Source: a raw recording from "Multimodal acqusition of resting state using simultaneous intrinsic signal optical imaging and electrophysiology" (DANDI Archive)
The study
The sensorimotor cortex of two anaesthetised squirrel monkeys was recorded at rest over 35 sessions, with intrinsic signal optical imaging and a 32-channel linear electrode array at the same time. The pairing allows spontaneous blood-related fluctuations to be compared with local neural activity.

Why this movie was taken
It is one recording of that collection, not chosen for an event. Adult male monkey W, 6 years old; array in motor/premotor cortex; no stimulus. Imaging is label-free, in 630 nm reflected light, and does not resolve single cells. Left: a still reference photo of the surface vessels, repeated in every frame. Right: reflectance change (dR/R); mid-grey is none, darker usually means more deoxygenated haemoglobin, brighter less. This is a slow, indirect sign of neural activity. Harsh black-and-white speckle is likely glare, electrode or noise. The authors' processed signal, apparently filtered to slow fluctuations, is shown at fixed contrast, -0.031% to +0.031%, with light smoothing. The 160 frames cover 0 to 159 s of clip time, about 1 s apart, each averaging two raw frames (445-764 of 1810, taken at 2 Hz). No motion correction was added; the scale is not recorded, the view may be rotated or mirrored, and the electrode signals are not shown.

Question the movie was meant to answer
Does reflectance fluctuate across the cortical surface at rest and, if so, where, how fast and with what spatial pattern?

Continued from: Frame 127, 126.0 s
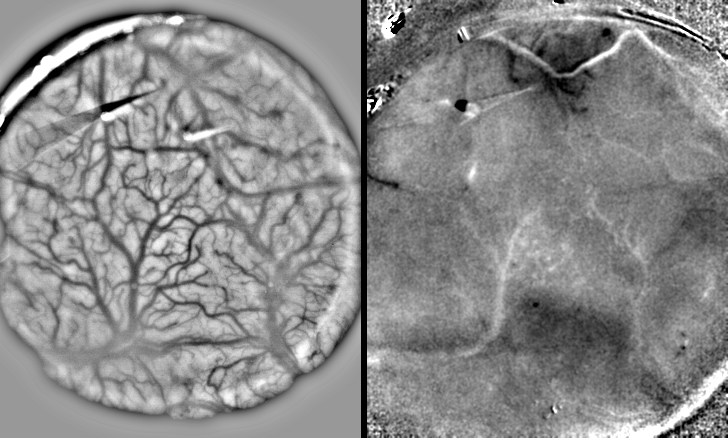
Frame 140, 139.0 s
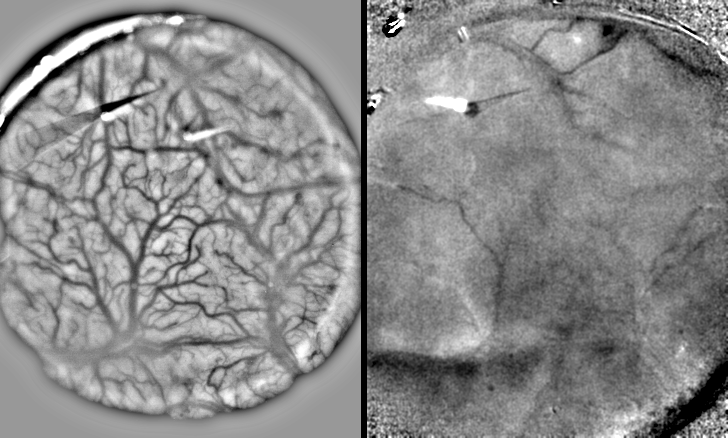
The cortex pales much of its lateral tissue and sends another dark pulse down the transverse vessel. Two dark patches beside the second trunk deepen from 128 to about 133 s, then thin; the branch draining them darkens from about 132 s and stands out by 135 to 137 s. Deoxyhaemoglobin moving downstream could produce that order, although venous filling could contribute.

The transverse vessel darkens in its outer part by 133 to 135 s; the darkness reaches the central vein's lower stem by about 138 s and is paler at its outer end by 139 s. Like the bright bolus of 118 to 126 s, it clears upstream first. The neighbouring flank branch brightens to about 137 s and then fades, probably carrying better-oxygenated blood from paler tissue. Electrode glare flips only after 135 s, so that reversal cannot explain the onset of either change.

Between the trunks the dark focus mostly dissolves by about 132 s, then a darker band forms below the lower confluence, suggesting blood volume or deoxyhaemoglobin rising there. The upper confluence's dark fan also clears by 132 s; thin dark branches return around 137 s, when movement is harder to exclude.

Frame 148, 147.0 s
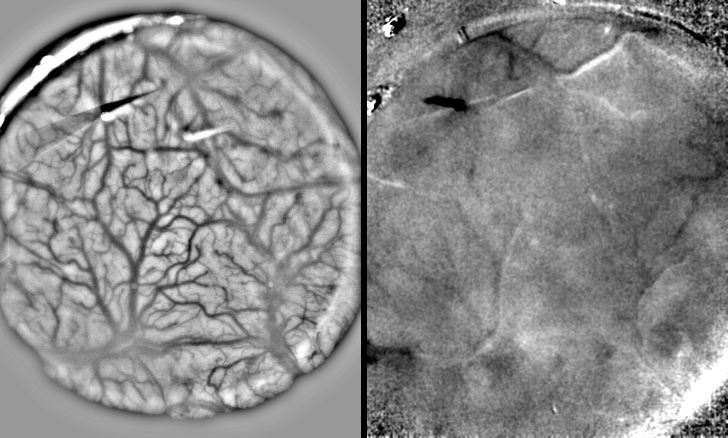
The cortex turns over its deoxygenated load: the lower central territory clears while the far upper and upper lateral tissue darkens. The dark band below the lower confluence weakens by 142 s and mostly dissolves by 147 s, and tissue just above it pales. Inflow there has probably overtaken oxygen use, or blood volume has fallen. The central vein's lower stem turns faintly bright from about 144 s, after that tissue began to pale, as expected if better-oxygenated blood is reaching its outlet.

Beside the second trunk, a pale patch appears by 140 to 142 s and widens up to a sharp, vessel-like edge, while a branch further up stays dark. Neighbouring territories therefore remain out of phase.

Near the upper confluence, dark branches turn bright by 142 s, just as the transverse vessel's dark path vanishes. The window margin reverses then too, and electrode glare follows by 144 s, so movement may contribute to these rapid line reversals. It less easily explains the broad darkening beyond the electrode, which builds from 143 s.

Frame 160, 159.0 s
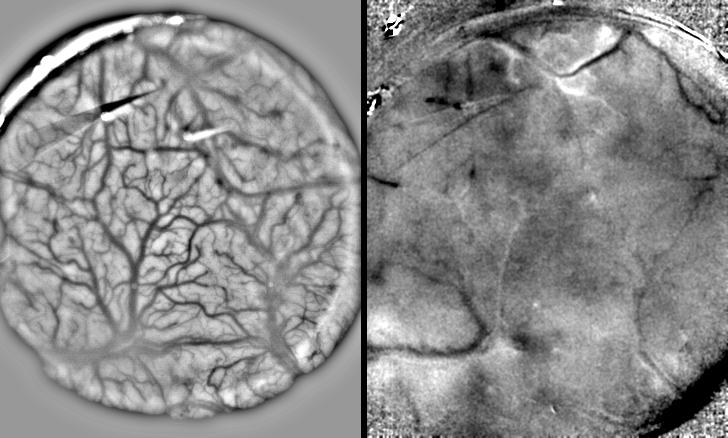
The cortex again passes through a weak-contrast state near 152 s, as near 97 and 107 s, and emerges with dark blood loaded into different outlets. The second trunk's lateral branch darkens sharply from its outer end by 153 s, after diffuse darkening around it at 149 to 151 s. The darkness reaches the trunk by 155 to 157 s, and the outer branch clears first by 159 s, as expected of a deoxygenated bolus, though venous filling could contribute.

On the flank, the lower trunk turns from bright to dark between 155 and 159 s, joined by its curving branch, while tissue on both sides pales. Deoxyhaemoglobin is probably washing into that outlet. Between the trunks, tissue darkens from 151 s, then its lower part brightens by 159 s, so inflow there probably recovers.

Upper-confluence branches brighten as the nearby margin shifts, so movement may contribute there. Across the clip, resting fluctuations last seconds to tens of seconds and differ between regions, without an established rhythm or proven neural cause. Because the field average stays near zero, these differences show relative changes between territories, and a swing shared by the whole cortex would be missing.

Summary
Neurons and glia use oxygen, arterioles set its supply, and surface veins collect what leaves each territory. At 630 nm this balance appears mainly as deoxyhaemoglobin, with blood volume contributing. Without stimulation, the cortex kept redistributing this load. Bright draining branches at 0 s gave way to a dark central vein by 5 s. At 31 s the flank's transverse vessel was dark while the central vein was pale. A dark focus between the lower trunks, about 0.03% below reference, was deepest at 46–48 s and had turned pale by 53 s. A fan of dark branches at 57–61 s came with a field-wide paired-edge relief, so movement explains part of it. Tissue between the trunks brightened broadly near 88–91 s. Contrast was weakest at 107 s, and many vessels had reversed sign by 110 s. A bright pulse (118–126 s) and a dark one (133–140 s) along the transverse vessel cleared from its outer end first. By 159 s the flank's lower trunk and curving branch were dark. Inflow and oxygen use probably drifted in and out of balance locally, but vessel calibre and movement also contribute.

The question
Partly answered. Reflectance clearly fluctuates at rest, in tissue and along veins, with a spatial spread near 0.009% in the first minute and 0.006% later. Individual changes develop over seconds and last from a few seconds to tens of seconds. Nearly all the variation is slower than about 0.09 Hz and little is slower than 0.01 Hz, which looks like the filter's band, so 0.1 Hz vasomotion cannot be tested. The pattern is patchy in tissue and branching along vessels. Territories often have opposite signs, as at 31 and 159 s, but the field average stays near zero throughout, as it would if the shared signal had been subtracted. In fMRI such subtraction by itself creates negative correlations without a biological basis (PMC6664052), so the opposition shows relative differences only and a cortex-wide swing would be hidden. No stable rhythm or consistently travelling wave was established. Narrow lines are less trustworthy than broad tissue changes, most of all at 56–65 s. Neural origin is not addressed.

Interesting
1. Below the junction of the transverse and central veins, dark and bright lines run side by side (31 s), each matching its tributary, when other vessels show almost no sideways relief. Blood from two territories may flow unmixed. Low-to-moderate confidence: over the clip the contrast between the two lines follows relief in vessels elsewhere (r = 0.65) at least as well as the tributaries' difference (r = 0.51), and at 60–64 s movement fits better. Motion registration, multiwavelength oximetry and flow imaging would test this.

2. Tissue sometimes changed seconds before its vein (41, 128–137 s), suggesting capillary-to-vein transit, but this does not hold over the clip. Central tissue and its vein, and lateral tissue and its branch, vary together (r about 0.7) with the vein, if anything, 1 s earlier; other tissue–vein pairs tried showed no clear lag. Along the transverse vessel, two pulses cleared upstream first (118–140 s), one downstream first (71–79 s), and two showed no downstream delay (22 and 30 s). Transit is therefore unproven. The whole recording, unfiltered, with tracer transit times would test it.

3. Contrast weakened near 97, 107 and 152 s. Around 107 s vessels over the field flipped against tissue together, from mostly dark at 104 s to mostly bright at 110 s. A shared driver, such as blood pressure or arousal-linked vascular tone, could act across territories. Low confidence, since episodes are few and a small shift in position or focus could also invert vessel contrast. Simultaneous pressure, respiration, motion and electrode traces, with the field average kept, would separate these.

